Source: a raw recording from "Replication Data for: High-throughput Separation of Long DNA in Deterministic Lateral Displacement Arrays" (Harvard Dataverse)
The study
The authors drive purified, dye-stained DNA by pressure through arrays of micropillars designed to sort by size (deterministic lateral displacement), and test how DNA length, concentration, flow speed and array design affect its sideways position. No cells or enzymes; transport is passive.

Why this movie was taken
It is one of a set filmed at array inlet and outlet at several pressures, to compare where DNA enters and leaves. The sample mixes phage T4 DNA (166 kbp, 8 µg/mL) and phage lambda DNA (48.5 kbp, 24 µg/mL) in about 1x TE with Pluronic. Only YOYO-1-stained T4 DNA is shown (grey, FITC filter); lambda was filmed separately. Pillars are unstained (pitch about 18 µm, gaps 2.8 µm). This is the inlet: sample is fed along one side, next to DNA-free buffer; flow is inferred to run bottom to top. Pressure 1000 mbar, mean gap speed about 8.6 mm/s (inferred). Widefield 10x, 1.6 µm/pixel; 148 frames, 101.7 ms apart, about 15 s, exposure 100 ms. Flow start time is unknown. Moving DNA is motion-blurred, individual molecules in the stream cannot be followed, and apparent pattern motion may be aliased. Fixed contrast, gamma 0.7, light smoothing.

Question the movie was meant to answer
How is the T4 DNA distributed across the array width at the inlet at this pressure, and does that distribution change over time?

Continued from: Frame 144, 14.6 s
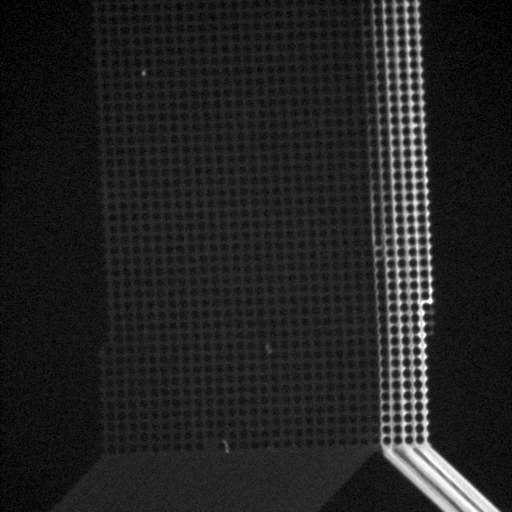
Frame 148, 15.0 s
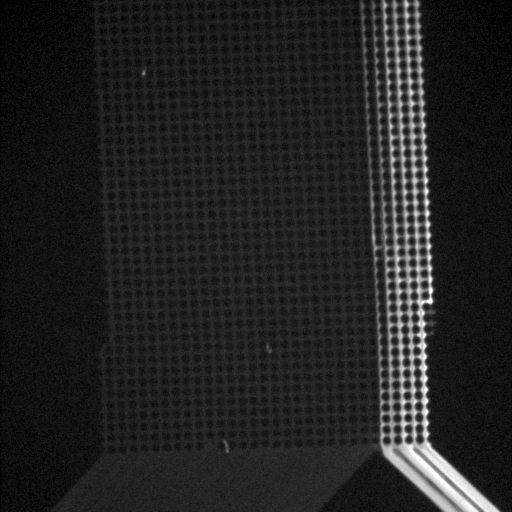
T4 DNA fills its outermost buffer-side lane again, while the stream as a whole keeps to the wall-side lanes. That lane faded before its far end at 14.6 s, but DNA is traceable farther along it by 14.7 s and clearly reaches the end of the view at 15.0 s, stronger there than at any earlier time. The cross-link swings up and down meanwhile, and the second lane remains visible too. This favours a varying supply past a fixed diversion over storage and release at the link or strict exchange between the two lanes.

The spot a few rows past the link is at its brightest in these last frames, after doubling between about 3 and 9 s and then holding. It stays put in the flow, so DNA has probably gathered there, and this is the one lasting change inside the stream.

Nearer the wall, patchy DNA at 14.6 s gives way to a denser stretch in the two wall-side lanes at 14.8 s, then evens out by 15.0 s, consistent with brief crowding or uneven feed.

At the recording's end, DNA has not progressively spread into the buffer, and the lodged objects still hold. The inlet distribution is therefore stable in position but fluctuating in content; how far coils are displaced overall needs the outlet.

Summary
Pressure carries YOYO-1-stained T4 DNA, with lambda DNA unseen through this filter, into a tilted pillar array beside DNA-free buffer. In such arrays generally, small objects follow the fluid across columns, while larger ones are bumped along the tilt. Long DNA can also stretch, snag and crowd, so its effective size is not fixed.

At 0.0 s the DNA already enters through about five lanes along the sample-side wall and mostly follows the slanted columns, also filling a sixth lane where the wall steps outward. These limits hold to 15.0 s, but the lanes' contents fluctuate between exposures. From 11.8 to 12.0 s a bright stretch advances end to end along one lane at about 3 mm/s, best explained by a compact clump smeared by its motion; that speed is what the fluid should average between and within the gaps. Most dense patches move along their lanes at 1.5 to 3 mm/s, while a few stay compact for one exposure, as at 5.7 s. The fluctuation grows from about 4 to 9% of the signal near the entrance to 9 to 25% at the far end, so uneven supply explains only part of it and much arises or is amplified among the pillars. One spot in the outermost lane, a few rows past a fixed cross-link, doubles in signal between about 3 and 9 s and stays bright. Objects lodged among buffer-side pillars stay put.

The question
At this pressure T4 DNA occupies a narrow band against the sample-side wall, about five lanes and a sixth of the array width at entry, six lanes beyond the wall step, with little signal across the buffer. Its position does not drift or broaden from 0.0 to 15.0 s. Its lane-to-lane content changes reversibly, apart from the local build-up past the cross-link and a rise of about 8% in the band as a whole. The outermost lane reaches the far end clearly at 11.2 and 15.0 s and is nearly lost there at 2.3 s. Neighbouring lanes fluctuate almost independently, so regular exchange between them is not supported.

The movie answers clearly for the position and stability of the band, and partly for its internal profile, because contrast is fixed, the brightest points saturate and individual coils are blurred. It covers 15 s after an unknown start and cannot show total displacement, which needs the outlet.

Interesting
First, DNA repeatedly brightens at one cross-link between the two buffer-side lanes, and gathers just beyond it. The site also appears in the separate lambda recording at this pressure, where it is very bright. In the T4 recording at 100 mbar a faint thread sits there although that lane carries almost no DNA. A lodged object that holds DNA of both kinds is therefore likely, perhaps at a damaged pillar. How it diverts coils is unclear, since link and lane brightness hardly correlate. Imaging the pillars in brightfield, and running tracer beads, would help.

Second, fluctuation grows along the array. The separate lambda recording shows the same: about 1 to 3% at the entrance, 4 to 22% at the far end. Crowding, snagging or random lane steps could cause this. Elastic waves known from lambda DNA at 400 µg/mL, about four times its overlap concentration (PMC10893274), are less expected at 32 µg/mL in all. Diluting the DNA and filming with short exposures would test it. The feed streaks' own cause is unknown.

Third, short threads stay lodged where almost no DNA flows, and are present in the 100 and 3000 mbar recordings too. The one at the entrance also glows faintly in the lambda channel. They could be snagged, stretched DNA or broadly fluorescent fibres; I favour neither strongly. DNase treatment should remove accessible DNA but spare most fibres; imaging before loading would also help.

